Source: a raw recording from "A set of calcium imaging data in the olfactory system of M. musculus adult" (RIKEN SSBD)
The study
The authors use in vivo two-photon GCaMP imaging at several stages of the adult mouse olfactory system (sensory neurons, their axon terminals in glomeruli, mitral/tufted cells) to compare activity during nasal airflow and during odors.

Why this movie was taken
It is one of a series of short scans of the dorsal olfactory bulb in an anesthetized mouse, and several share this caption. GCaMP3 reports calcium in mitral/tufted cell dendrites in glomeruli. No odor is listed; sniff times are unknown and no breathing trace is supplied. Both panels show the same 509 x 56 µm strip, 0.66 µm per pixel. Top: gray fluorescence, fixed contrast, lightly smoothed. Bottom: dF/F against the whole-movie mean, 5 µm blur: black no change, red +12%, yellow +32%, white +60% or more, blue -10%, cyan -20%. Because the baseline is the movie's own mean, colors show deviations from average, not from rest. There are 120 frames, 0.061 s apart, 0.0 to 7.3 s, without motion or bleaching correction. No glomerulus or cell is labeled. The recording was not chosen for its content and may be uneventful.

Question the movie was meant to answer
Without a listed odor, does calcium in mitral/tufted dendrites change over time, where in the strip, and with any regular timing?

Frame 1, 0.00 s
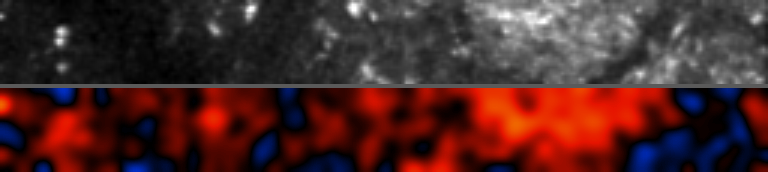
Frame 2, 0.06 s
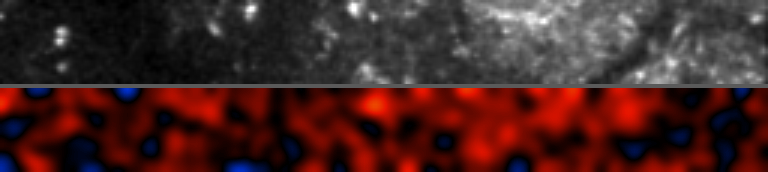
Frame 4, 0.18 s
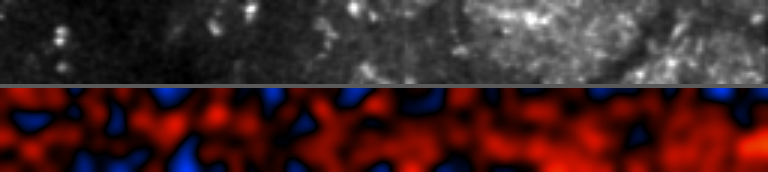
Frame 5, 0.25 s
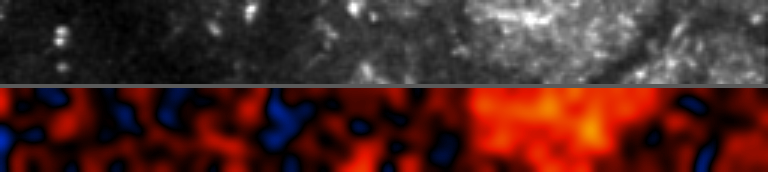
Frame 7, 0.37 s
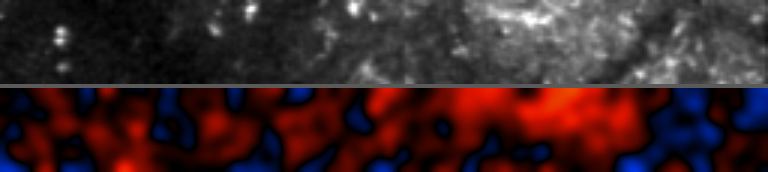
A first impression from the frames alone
A very bright structure inside the cycling patch barely joins the rhythm or opposes it. In the close-ups a spot near this structure stays dark or slightly negative while the surrounding tufts are high (0.00, 0.37, 0.61, 1.66, 2.88, 4.97, 6.87 s). It stays neutral or slightly positive while they are low (2.27, 2.64, 5.21, 6.26 s). It seems to overlie a bright soma, thick dendrite or dense bundle. A multiplicative artifact above the patch, such as blood absorption or a change in laser or collection efficiency, should change bright and dim structures by the same fraction, so a fixed exempt spot argues against it. The structure may be a cell or process outside the driven tuft population, or one with high resting fluorescence and hence small dF/F. It is not exempt in every frame (0.25 s), and small axial movement could give it an opposite sign.

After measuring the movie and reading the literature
Bright spot follows the rhythm, but more weakly
A bright structure inside a rhythmically active patch of a mouse's smell-processing brain region was thought to ignore or oppose the patch's rhythm, but measurement shows it moves in step with the patch, with part of it responding less strongly.

In this odor-free scan a large tuft patch, probably one glomerulus, cycles at 2.73 Hz, a rate plausible for breathing though no breathing trace exists. The first reader saw a bright structure in it that seemed to stay out of the rhythm or go against it. A weaker response is there; exemption and opposition are not.

What could not be tested comes first: no z-stack, raw values, axial motion or breathing trace, and the probable source paper could not be read.

The core matches the sign of the patch in 48 of 53 strong-rhythm frames and a zone about 10 µm above it in 49 of 53. The exceptions are no more than a weak in-phase response plus noise predicts. Slopes against the patch are 0.83 (0.75-0.93) and 0.62 (0.51-0.71), in phase and similar in both halves.

How unusual is this? At the 5 µm blur the core is not: 11% of 480 control points have a lower slope against their surroundings. At native resolution, 4 of 10 unclipped bright core pixels fall in the lowest 1-2% of the patch (0.39-0.45), while 5 follow normally. Two adjacent bright blobs have slopes of 1.21 and 0.96. So only part of the structure is weak, and brightness alone is not the reason.

The simplest reading, by inference, is a weakly modulated element with high resting fluorescence among cycling dendrites. Its residual signal is slow (autocorrelation 0.43, exceeded by 0.8% of controls) but not exceptionally large, and correlates 0.28 with a sharpness measure, so focus may contribute.

Could processing have produced it? The movie-mean colours, without bleaching correction, and the selected frames produced much of the apparent opposition: the weak zone is opposite in 10 of 62 frames in uncorrected colours. The blur mixes neighbours. Gray clipping reaches 43% at the core, but unclipped pixels are also weak. Lateral shifts, about 0.1 µm, do not account for it.

Of three other movies, all show the rhythm and one, movie 06, has a clear interior counterpart: a star-shaped cell with slope 0.45, lower than all but 1.6% of controls. Other bright structures there follow fully.

Diversity within a glomerulus is known. The nearest paper opened, PMC6597857, shows sister tufted cells differing in inhalation-linked timing; PMC7378796 finds only 67.5% of tufted and 17.8% of mitral cells significantly locked. What remains new is one modest odor-free example of reduced amplitude, of unproven identity.

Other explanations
1. Ordinary patchiness of drive or indicator, no special object (about 27%). For: 11% of 480 controls have lower ring-relative slope; patch slopes run 0.74-1.40. Against: upper-core pixels in the lowest 1-2% and stable; slow residual rare among controls.

2. Motion or focus as main cause (about 10%). For: lateral shift is rhythmic (left-half dx correlates 0.48 with the rhythm); a crude sharpness measure correlates 0.28 with the core residual and -0.22 with the rhythm, so some axial contribution is possible. Against: lateral SD is about 0.05 native px (0.1 µm) by a method that recovers imposed shifts within about 10%; removing it leaves slopes 0.87 and 0.62.

3. Display or detector saturation (about 5%). For: gray clips in up to 43% of frames at the core. Against: unclipped upper-core pixels are still low; the colour panel, made separately from raw data, gives 0.83 against 0.81 from gray; a bright soma reaches +25%. Raw values unavailable.

4. True opposition or exemption (about 2%). Against: in-phase in both halves, and opposite frames no more than noise predicts.

5. Detector offset (about 1%). It dilutes dim pixels most, so would make bright ones look more modulated (inference).

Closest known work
Nearest opened: PMC6597857 (passages). Sister tufted cells and the glomerular signal were imaged together under artificial inhalation; cells of one glomerulus differ in latency, time to peak and duration. Same: elements of one glomerulus do not follow the breathing cycle identically. Differs: odor-evoked, GCaMP6f, somata, timing. Left as new: only a single odor-free example of reduced fractional amplitude in part of a cycling tuft patch.

PMC7378796 (passages opened): imaging under anesthesia, 67.5% of tufted and 17.8% of mitral cells locked significantly to sniffing. Same: weakly or unlocked output neurons are common. Differs: somata, neuropil subtracted.

PMC6175855 (passages opened): a glomerulus's neuropil can respond while many mitral cells do not. Differs: optogenetic drive; neuropil signal there is mainly input.

PMC5890244 (abstract only): sister mitral/tufted cells respond diversely to odors in awake mice. Differs: awake mice, odors.

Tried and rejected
Phase correlation returned exactly zero shifts on enlarged frames; replaced by a gradient fit, which recovered imposed shifts of 0.1 to 0.3 px within about 10%. Brightness as a general cause: blurred brightness and slope correlate only -0.17 in the patch, and many bright blobs elsewhere have slope above 1. Opposition: rejected by sign counts and simulation. Residuals were first compared at only four chosen points; all control points show the slowness is rare but the size is not. My first reading that the core's absolute modulation is not reduced rested on blurred data and was dropped for the upper core: unclipped pixels are near the patch 25th percentile. The reader's argument against a multiplicative artifact holds only in part, because a static bright pedestal could dilute a common change in the signal around it.

